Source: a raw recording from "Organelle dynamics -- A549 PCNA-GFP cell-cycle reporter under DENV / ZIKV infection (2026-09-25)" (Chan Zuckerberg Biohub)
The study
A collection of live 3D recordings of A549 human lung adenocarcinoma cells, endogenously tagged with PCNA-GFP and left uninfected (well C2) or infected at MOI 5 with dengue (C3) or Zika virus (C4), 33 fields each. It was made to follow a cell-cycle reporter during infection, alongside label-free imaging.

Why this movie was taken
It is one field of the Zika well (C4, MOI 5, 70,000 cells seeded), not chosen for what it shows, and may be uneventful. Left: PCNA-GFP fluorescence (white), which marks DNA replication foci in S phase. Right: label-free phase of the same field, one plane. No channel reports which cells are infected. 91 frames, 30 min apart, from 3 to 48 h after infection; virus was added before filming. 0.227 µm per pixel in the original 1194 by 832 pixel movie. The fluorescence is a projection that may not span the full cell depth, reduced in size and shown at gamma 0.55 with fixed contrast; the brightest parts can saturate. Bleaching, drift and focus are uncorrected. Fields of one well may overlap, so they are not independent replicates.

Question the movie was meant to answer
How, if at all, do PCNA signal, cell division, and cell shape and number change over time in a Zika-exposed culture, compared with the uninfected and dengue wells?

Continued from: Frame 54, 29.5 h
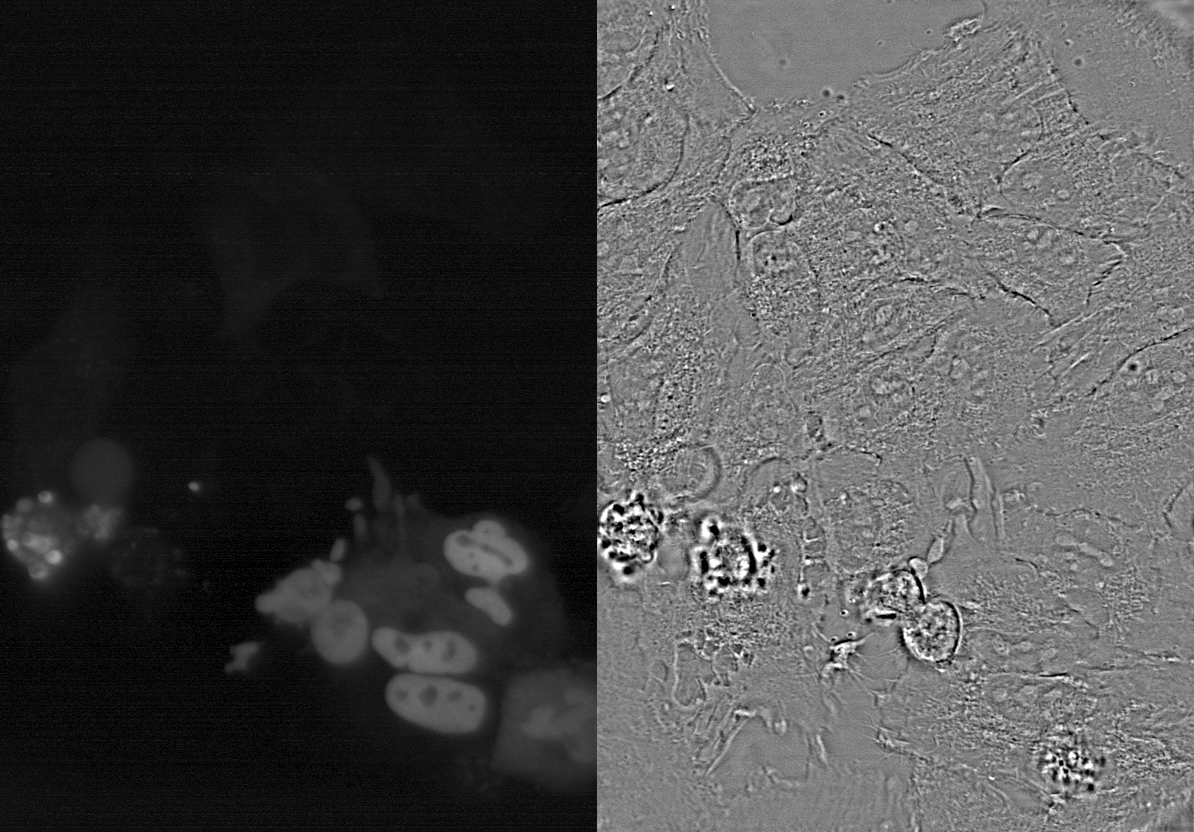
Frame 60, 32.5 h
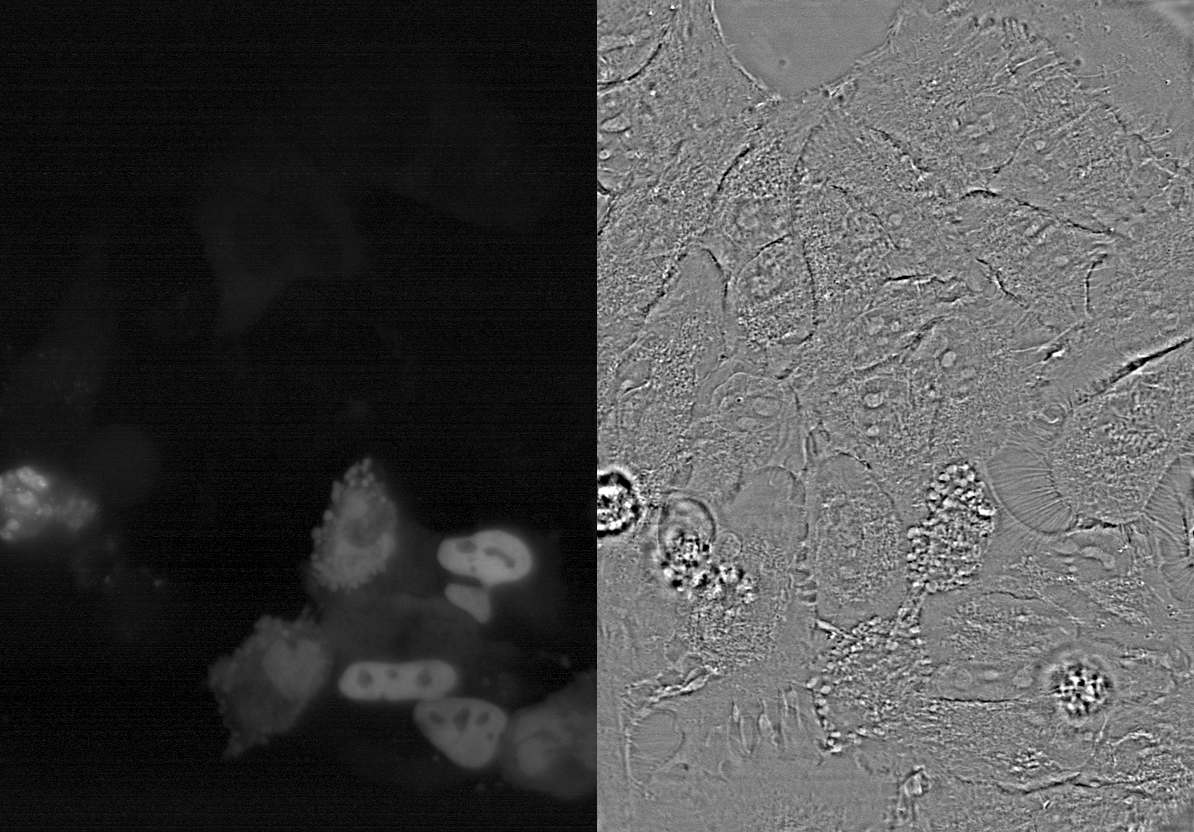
The lobed-nucleus cell's two daughters are failing to return cleanly to interphase. They pull apart and elongate by 30.0 h, but from 30.5 h the upper daughter is studded with small round blebs, and both still have beaded margins at 32.5 h. Earlier PCNA-bright daughters had flattened within about an hour. Sustained blebbing suggests high cortical actomyosin tension or weak membrane-cortex attachment. The lower daughter regains only a modest nuclear excess of PCNA from about 31.0 h. The upper keeps most PCNA in its cytoplasm around a dimmer nucleus, so import or retention may be defective. This could follow faulty mitosis after the long S phase, or be early death, though slow recovery remains possible and infection untested.

The 14 h cell's daughters show no foci 7.5 h after division, consistent with G1; the upper keeps its small nuclear lobe. Beside them lie two separate cells that now touch: the flat one with a smooth nucleus in view since about 13 h, and the one that spread in at 25 h, whose PCNA still fills its cytoplasm and marks an irregular, weakly bounded nucleus after more than 7 h. The dying edge cell keeps its bright PCNA fragments, strengthening death.

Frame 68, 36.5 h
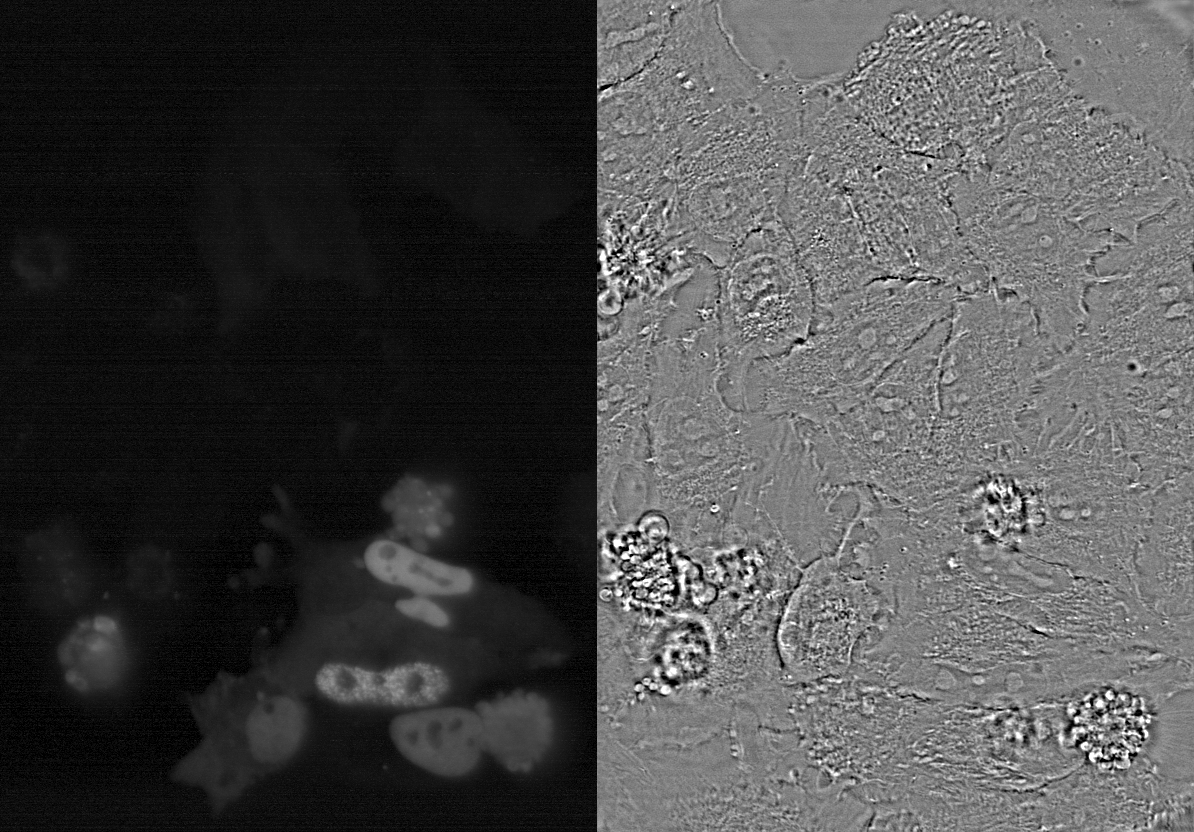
The lobed-nucleus cell's daughters now take opposite courses. The upper one keeps blebbing, pulls in from 34.0 h and is a small refractile sphere by 35.0 h, with PCNA no longer marking a nucleus, so it is probably dying by apoptosis. The lower one loses its blebs, extends pointed protrusions and holds smooth PCNA in a clear nucleus: a slow recovery, not the shared failure I suggested.

The 14 h cell's elongated daughter re-enters S phase: foci emerge around 34.5 to 35.0 h and are dense by 36.5 h, putting G1 near 10 h. Its sister, with the extra nuclear lobe, stays smooth, perhaps delayed by missegregation.

The PCNA-rich cell touching the flat smooth nucleus contracts and blebs by 36.0 h, after 11 h with PCNA spread through its cytoplasm, so it is probably dying too. In the sheet, a PCNA-poor cell near the edge has stayed contracted and refractile since 34.0 h, favouring death over mitosis.

Two other PCNA-poor cells probably divide instead. One is a smooth sphere at 33.5 h and two spreading bodies at 34.0 h; another rounds on retraction fibres at 35.5 h and is a broad, granular, respreading patch by 36.0 h. Division and loss therefore proceed side by side, and infection remains untested.

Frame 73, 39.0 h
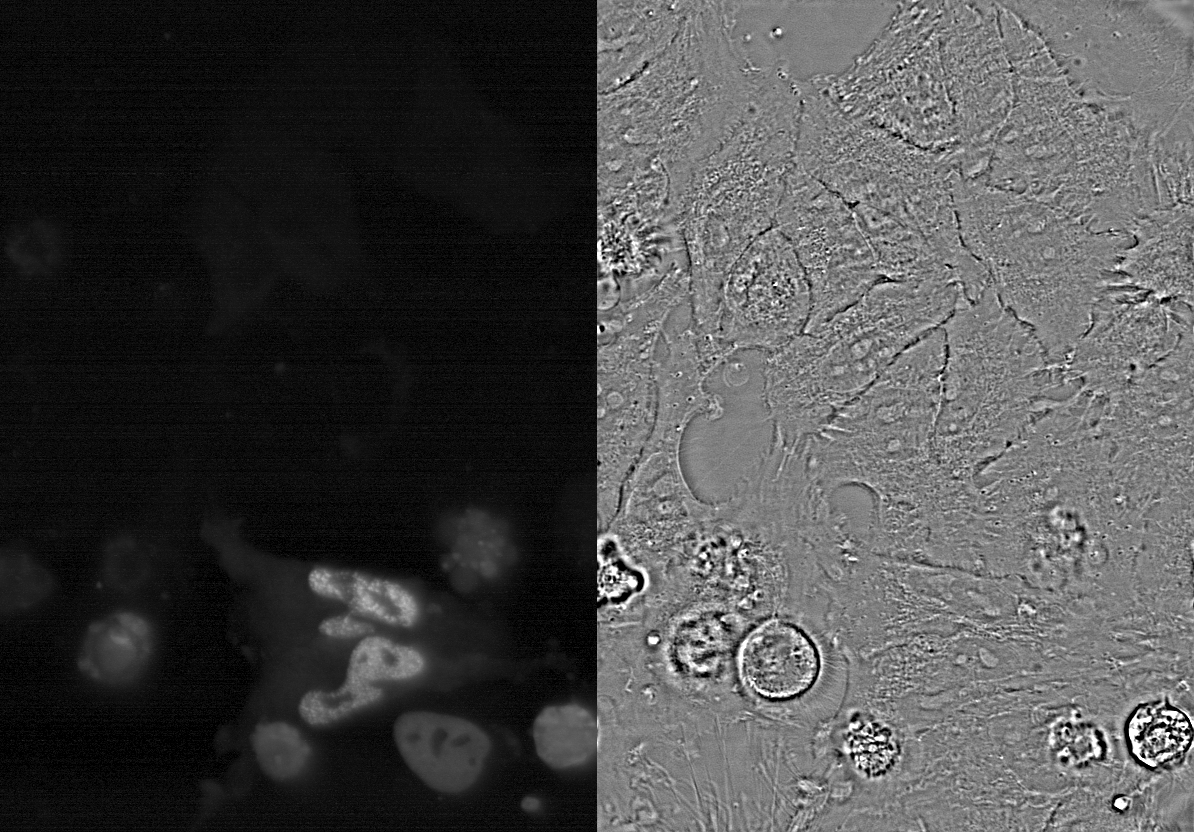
The lagging daughter of the 14 h cell has now entered S phase. Its PCNA is smooth through 38.0 h, then forms dense foci at 38.5 h in the main nucleus and small lobe together. So the lobe imports replication factors and answers the same CDK signal, whether or not a bridge joins it to the main nucleus. Its G1 lasted about 13.5 h against roughly 10 h in its sister, so abnormal nuclear segregation may have slowed S-phase entry but did not block it. The sister keeps replicating while its nucleus bends.

The lobed-nucleus cell's surviving daughter retracts its protrusions and is a blebbing ball by 38.5 h. With no S phase seen since division, death is likelier than mitosis, so its recovery was temporary. The contracted PCNA-rich cell moves away from the flat smooth nucleus and stays round, also probably dying. A PCNA-poor cell becomes a smooth sphere at 39.0 h, perhaps mitotic, while a gap widens in the sheet above. Infection remains untested.

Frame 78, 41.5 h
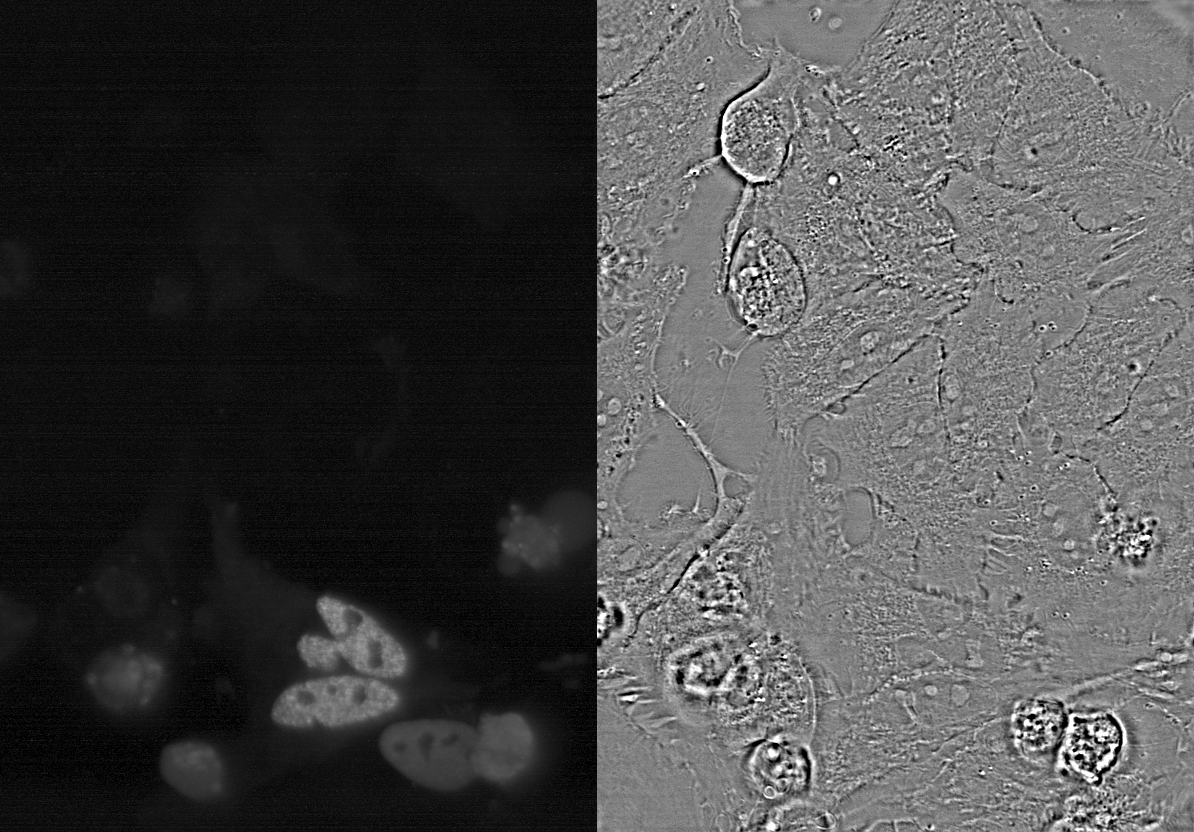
The smooth PCNA-poor sphere was mitotic: it elongates at 40.0 h, is cleaved into two touching cells by 40.5 h, and the pair flattens by 41.5 h. In the upper sheet another cell draws in at 40.0 h and is replaced by two raised bodies at 40.5 h, which respread within an hour, so it probably divided too. Quick respreading late in this Zika-exposed culture shows that slow recovery is not universal.

Beside the widening gap, two granular cells instead contract gradually from 39.5 h and remain rounded on tethers. Cortical tension with weakening adhesion fits; early death or slow mitotic entry remains possible.

The 14 h cell's daughters are still replicating, with dense fine foci about 7 h and 3 h after onset. Their nuclei become compact and lie closely together, and the small lobe now appears to meet its main nucleus. One cytoplasmic haze seems to surround both, but their staggered S-phase entry argues against shared cytoplasm. Several blebbing cells stay round without dividing, favouring death.

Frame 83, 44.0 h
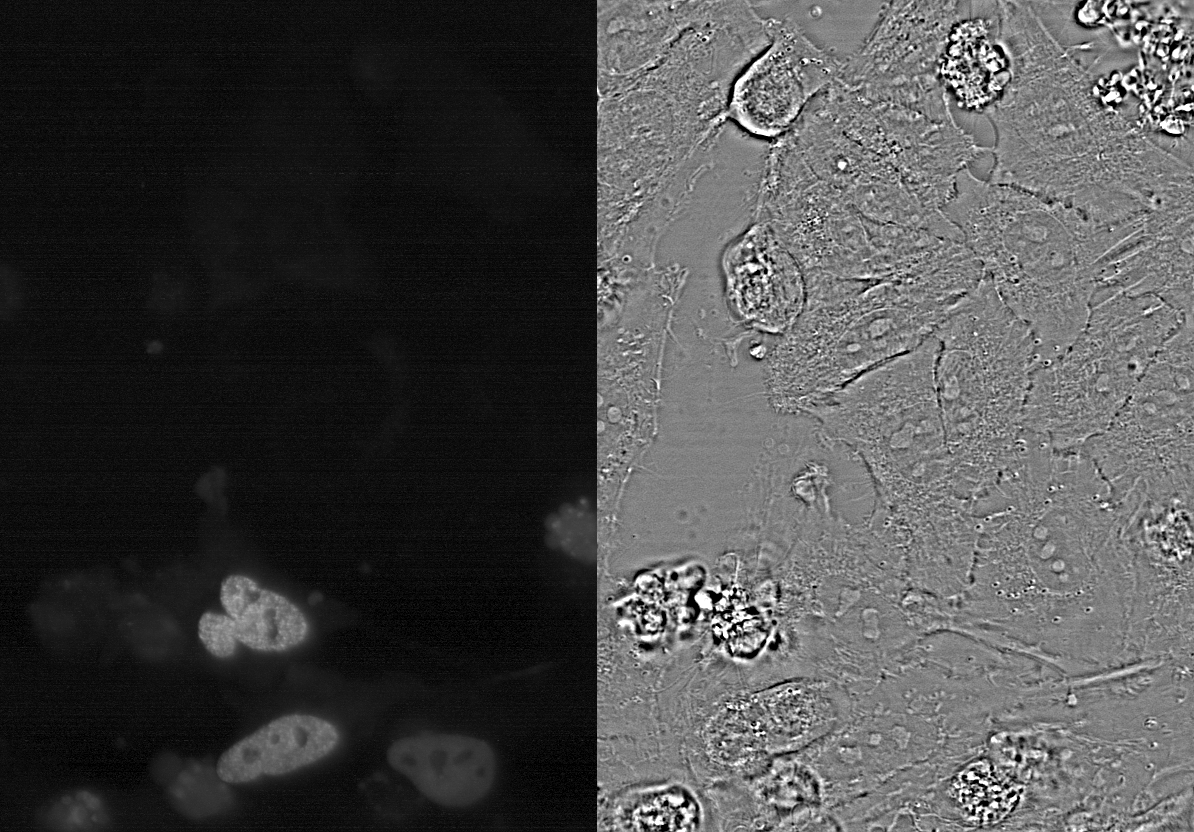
The 14 h cell's daughters are still copying DNA about 9.5 h and 5.5 h after onset, their PCNA in many fine foci. They slide apart, most clearly from 43.0 h, which settles that they are separate cells. The later one keeps its small lobe pressed against the main nucleus and trails a narrow, faintly PCNA-positive process.

The round PCNA-rich cell, back beside the flat smooth nucleus, loses nearly all its PCNA-GFP between 42.0 and 43.0 h, then much of its phase contrast. That fits membrane rupture releasing soluble protein late in death. Its flat neighbour keeps smooth PCNA.

The thin arm across the gap disappears by 42.5 h as two coarsely blebbing, PCNA-poor bodies appear below, probably cells contracting and dying, and the gap widens. Similar bodies appear in the upper sheet at 43.5 h; some may be drifting dead cells. The two tethered granular cells remain undivided after 4.5 h, making prompt mitosis unlikely. Death is clearly increasing, but infection remains untested.

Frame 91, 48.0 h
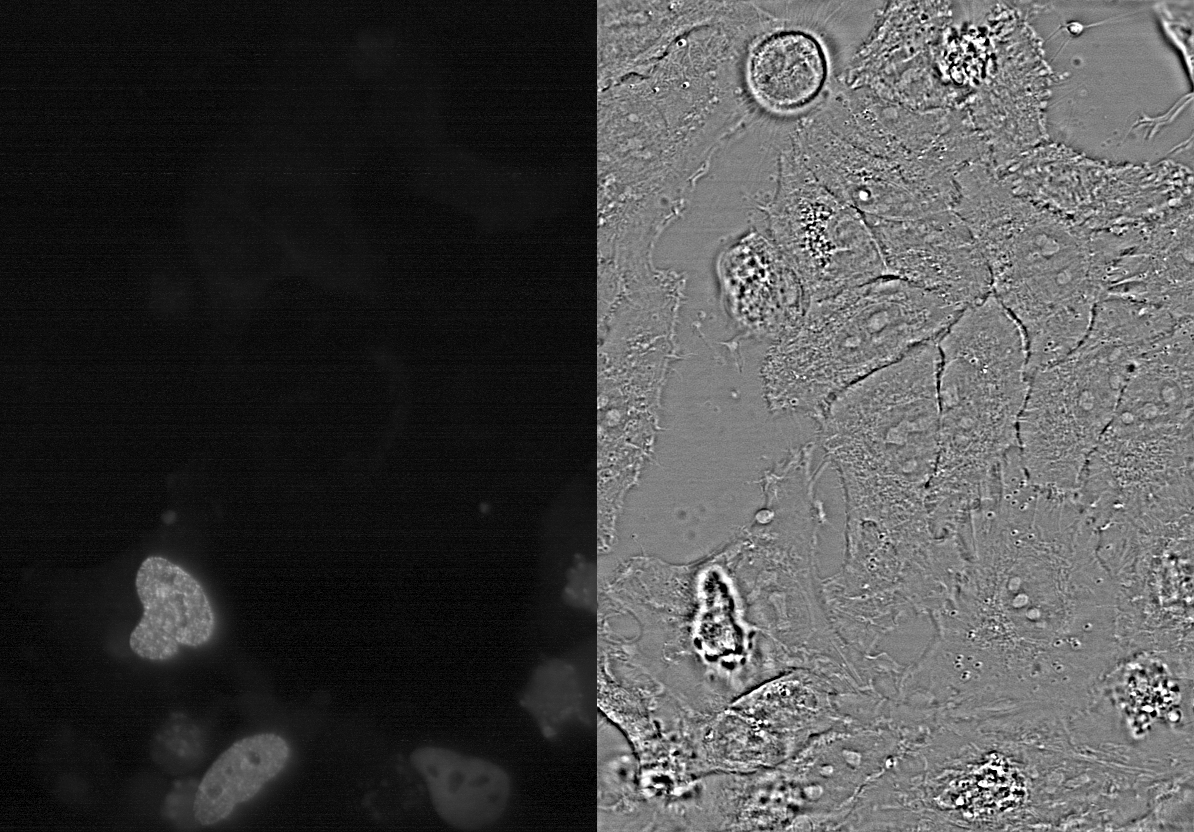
The 14 h cell's later daughter is still replicating, about 9.5 h after onset, while its small nuclear lobe becomes broadly joined to the main nucleus. The cleft between them narrows from 45.5 h and leaves a kidney shape by 48.0 h, so one continuous, deformed nucleus is now likelier than a separate micronucleus, although overlap in projection could mimic this. Its PCNA foci become brighter and coarser from 47.5 h, fitting mid S. The sister keeps fine foci after about 13 h, still within the 14 to 15.5 h timed in uninfected nuclei.

One tethered granular cell spreads by 46.0 h, then rounds again into a smooth sphere at 48.0 h, so it is probably entering mitosis after all; the other stays contracted and granular. Beside the upper bare patch, a flat cell rounds at 47.0 h on retraction fibres, with a faint dark band that is probably its metaphase plate, and two spreading bodies with faint GFP replace it by 47.5 h: a late division.

Death continues alongside: a PCNA-positive balloon swells beside the flat smooth nucleus by 46.5 h and is gone by 47.5 h, leaving a lumpy body, probably after bleb rupture or retraction. The movie ends with replication, probable division and death coexisting, but without attributing any to Zika.

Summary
PCNA clamps DNA polymerase to its template, so PCNA-GFP foci report replication, while its spread through a rounded cell reports envelope breakdown. The cells cycled out of step. Two nuclei were replicating at 3 h, and the cell that lost its last foci by 7.5 h divided by 9.0 h. Two neighbours fired origins between 6.5 and 7.5 h and replicated for about 14 and 17 h; they then probably divided by 25.0 and 29.5 h. The first pair of daughters re-entered S phase near 35 and 38.5 h and was still replicating at 48 h. In the second pair, one daughter rounded and probably died by 35 h, and the other recovered briefly, then became a blebbing ball by 38.5 h.

PCNA-poor cells also divided, so weak signal did not mean arrest. The sheet filled bare substrate early, by spreading and division. Probable deaths appeared from about 17 h, took PCNA-bright cells from 23 h and accumulated after 27 h, and a gap widened from 39 h. Probable division continued to the end.

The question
The movie answers this partly. It shows replication throughout (3.0, 10.0, 21.5 and 48.0 h). By eye, about eight cells probably entered mitosis up to 20 h and about eight afterwards, the last at 47 to 48 h, so exposure to Zika did not stop replication or division across this field. Nor did it clearly slow replication: two timed S phases lasted about 14 h and one 17 h, against 14 to 15.5 h in four nuclei from two uninfected fields. Death is where the wells differ. About eight blebbing or refractile cells lie here at 48 h and more than ten in a second Zika field, and most cells of one sparse dengue field are rounded. Three uninfected fields hold none or one each and fill their space. The timing fits A549 cells elsewhere, which begin rounding about 24 h after Zika infection (PMC9431523). Infection therefore probably contributes to the deaths, but single fields were compared, fields may overlap, and no marker shows which cells are infected. Cell number was not tracked, because cells crossed the field edge, and PCNA intensity trends are unreliable with bleaching and focus uncorrected.

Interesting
1. Slow replication is not the signature of this culture. A 14 h S phase looks long by textbook values but is normal for these uninfected cells; only the 17 h one stands out, and one descendant was unfinished at about 13 h. I am fairly sure of the durations, less of the range, with few nuclei. Test: measure S phase in many cells of all wells, then stain for viral envelope or NS proteins.

2. PCNA that stayed cytoplasmic long after mitosis or spreading preceded death here: the 17 h cell's upper daughter and the cell that spread in at 25 h both died, and the other 17 h daughter recovered nuclear PCNA only briefly. In an uninfected field, daughters with cytoplasmic PCNA were still spread at 48 h, so the sign is not specific to infection. Poor import, a leaky envelope or early death could explain it. Confidence is low, with three cells. Test: track many lineages with a nuclear import reporter, a caspase reporter and a viral marker.

3. One daughter's nuclear lobe formed foci together with its main nucleus, and G1 lasted about 13.5 h against 10 h in its sister. The lobe may be a deformation of one continuous nucleus rather than a micronucleus. I am moderately sure of the timing, less of the continuity. Test: image lamin and DNA in 3D, and report p21.

